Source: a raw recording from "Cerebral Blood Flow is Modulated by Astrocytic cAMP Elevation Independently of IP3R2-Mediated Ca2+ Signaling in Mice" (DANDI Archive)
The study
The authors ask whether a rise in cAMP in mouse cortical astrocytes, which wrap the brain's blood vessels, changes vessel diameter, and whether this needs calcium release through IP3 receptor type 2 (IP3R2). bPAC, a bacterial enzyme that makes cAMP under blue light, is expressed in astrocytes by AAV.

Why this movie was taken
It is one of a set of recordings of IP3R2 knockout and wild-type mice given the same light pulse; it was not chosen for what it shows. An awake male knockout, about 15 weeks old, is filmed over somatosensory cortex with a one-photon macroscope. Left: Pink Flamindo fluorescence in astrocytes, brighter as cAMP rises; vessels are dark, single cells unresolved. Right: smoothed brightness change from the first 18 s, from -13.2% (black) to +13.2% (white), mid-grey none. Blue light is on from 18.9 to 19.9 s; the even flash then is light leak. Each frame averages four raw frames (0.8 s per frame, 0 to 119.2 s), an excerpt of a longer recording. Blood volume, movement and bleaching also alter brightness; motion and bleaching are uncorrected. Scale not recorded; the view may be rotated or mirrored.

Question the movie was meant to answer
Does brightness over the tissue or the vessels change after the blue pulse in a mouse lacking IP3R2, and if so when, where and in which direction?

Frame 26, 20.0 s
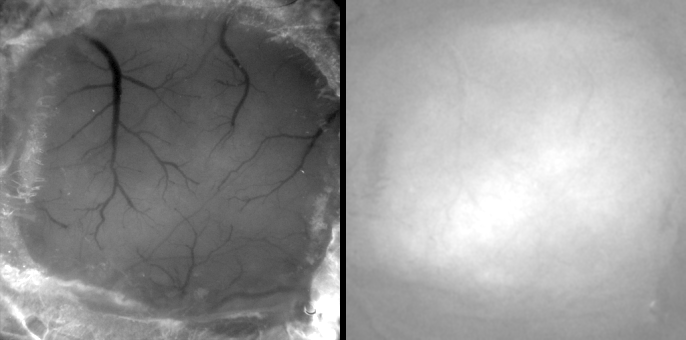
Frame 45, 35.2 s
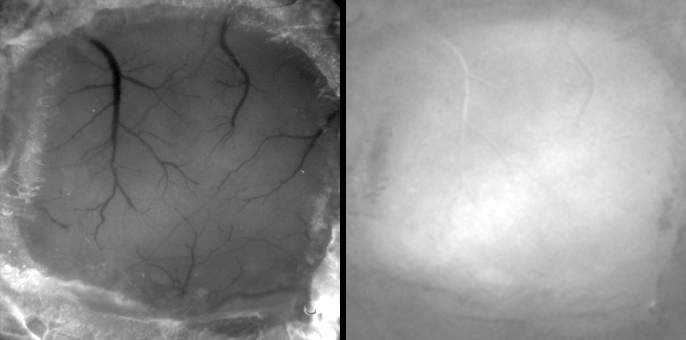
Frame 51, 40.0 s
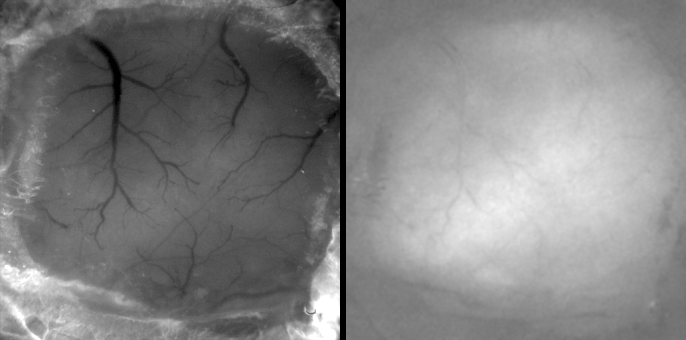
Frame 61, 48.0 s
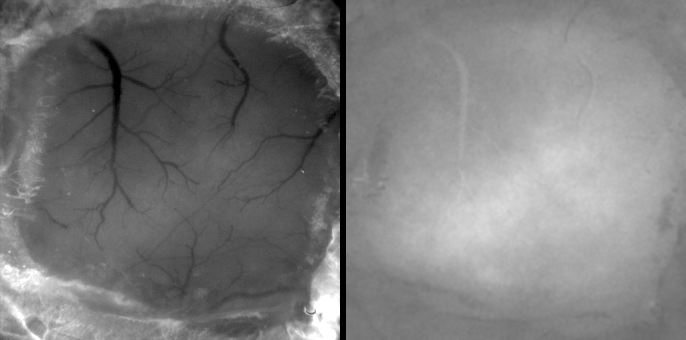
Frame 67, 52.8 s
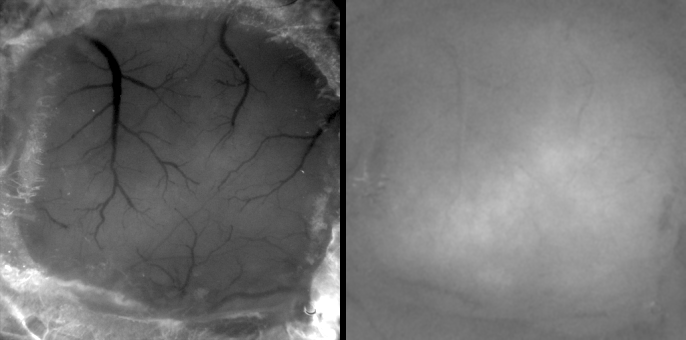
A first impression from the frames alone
Where the cAMP signal lasts longest is not where it was strongest: the lead passes from one lobe of the patch to a compact spot and then to the edge-tree area. Seen: from 20.0 to about 33.6 s the lobe of the patch below the trunk's fork is at least as bright as anywhere else. By 57.6-60.8 s the lead has moved to the compact central spot at the patch's other end. By 88.0-91.2 s the diffuse area near the edge tree, never the brightest at plateau, is the broadest remaining signal. Established: with a saturable sensor, regions holding different amounts of cAMP can share one plateau and then leave it at different times; bPAC dose and phosphodiesterase rate both set that time. Inference: Pink Flamindo may be near saturation during the flat 15 s plateau, so local duration rather than peak height would report cAMP load. Alternatively, clearance differs between regions. The display limit of 13.2% clips the patch and may hide plateau differences.

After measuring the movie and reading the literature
Where cAMP lasts is not where it peaks
After one blue flash, the astrocyte cAMP sensor brightens most in one part of the cortex but stays bright longest in another, in all six recordings from five mice; uneven blue light is the likeliest cause but is not proven.

What is seen: the part of the cortex that brightens most is not the part that stays bright longest. This holds in six of six recordings from five mice, three knockout and two wild type, with the longest-lasting area 73-132 px to the right of the tallest. It is therefore not special to mice lacking IP3R2.

In the main movie, with contrast undone, the lobe below the trunk fork leads on the plateau (13.2%, against 12.2% in the spot and 5.9% near the edge tree). The spot leads by 60 s, the edge area by 76 s. The lobe's two reversals exceed noise and end-level offsets; the edge's late lead over the spot is small after that correction. The same mouse repeats the sequence later and more weakly. The spot was already bright at plateau.

Could processing make this? Clipping cannot, since the values come from the other panel. Averaging 0.8 s per frame is too short to matter. The excerpt's missing later minutes limit the end baseline. One-photon projection mixes depths and spreads light, which could stretch decays and blur regions, but would not by itself move the maximum. Bleaching and blood volume are uncorrected and cost certainty near 70 s.

What is untested is the cause. The likeliest, at about even odds, is uneven blue light. The leak of the pulse is brighter on the right, its maximum lies nearer the long-lasting than the tallest area in six of six, and half-decay follows it after controlling height and resting brightness (partial r 0.61-0.95). If the sensor is near its ceiling, extra cAMP lengthens the signal instead of raising it. The flat plateau in this mouse fits; plateaus in the other four mice are less flat.

The evidence against is real. Random smooth maps do as well too often in three of six movies, removing a simple gradient leaves r -0.06 to 0.54, and a movie's own leak is the best predictor in only one of six. Dose alone predicts delayed copies of one decay, yet stretched copies fit better in 20 of 24 fits. Uneven bPAC expression or uneven clearance remain open. Light at the spot is not consistently raised, so dose does not explain it.

The first reader's rejection of height as a measure of persistence stands; saturation as the reason is inferred. The nearest work opened shows that blue-light duration sets amplitude and duration with this enzyme and sensor in HeLa cells. What remains new is a mapped mismatch, probably technical. The source paper could not be read. Regional persistence here should not be read as astrocyte biology without a dose map.

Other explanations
1. Uneven bPAC expression from AAV, about 0.2 for the broad pattern, likely for the spot. For: spot recurs in both recordings of this mouse at the same place while leak there is not raised. Other mice show small persistent patches elsewhere. Against: same side in 5 of 5 mice, unless injections were placed alike. No expression map.
2. Regional clearance (phosphodiesterase), about 0.2. For: stretch beats shift in 20 of 24 fits, leak not specific beyond a gradient, windows are placed over similar cortex. Against: mixed doses at different depths can also stretch a decay; camera-fixed position fits optics too.
3. Regional bleaching, blood volume or movement, about 0.07. For: shared fluctuations, 4.5% late fall, uneven end level. Against: lobe-spot and lobe-edge reversals exceed end offsets; the two recordings align to 0.1 px.
4. Blue photoactivation of the sensor itself, about 0.03. The sensor paper saw little increase without bPAC; no control here.
5. Display clipping: rejected.
6. One shared decay with duration simply following height (the reader's refuter): rejected; an unscaled common curve fits worst in all 24 group fits, and half-decay against height is rho 0.11-0.44.

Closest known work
Nearest: PMC5544736 (passages opened), the Pink Flamindo paper. Same: bPAC with this sensor; amplitude and duration depended on duration of blue light; Kd 7.2 uM; little response to blue without bPAC. Differs: HeLa cells, no map. Left as new: only that, across cortex, the tallest and longest-lasting places differ.
PMC8522238 (passages opened): bPAC/PACmn; longer light gave larger and longer cAMP currents (PACmn), amplitude saturates. Differs: neurons and oocytes, current readout, much faster decay (bPAC half-time 10 s after 50 ms).
PMC6981284 (passages opened): Pink Flamindo in mouse cortical astrocytes, cell-to-cell amplitude differences, viral transfer considered and argued against. Differs: noradrenaline, two-photon, no regional decay map.
PMC3831346, PMC4596023 (abstracts only): phosphodiesterases shape cAMP in striatal neurons; relevant to the clearance rival only.

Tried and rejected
- Display clipping as cause: rejected.
- One shared decay: rejected.
- Pure delay (dose only): stretch fits better in 20 of 24, tied in 1, delay slightly better in 3.
- My first claim that the leak map singles out dose: weakened. Fails a smooth-map null in 3 of 6 movies and mostly vanishes once a linear gradient is removed. Leave-one-out leak map from other mice: rho 0.08-0.66.
- Locally stronger light at the spot: not supported.
- Barrel-like lattice in high-pass maps: none convincing by eye, not tested formally.
- Toy model: first run mostly out of its time window. Rerun gave 4-13 s later half-decay per dose doubling with first-order clearance; the saturable version ended unrealistically abruptly.

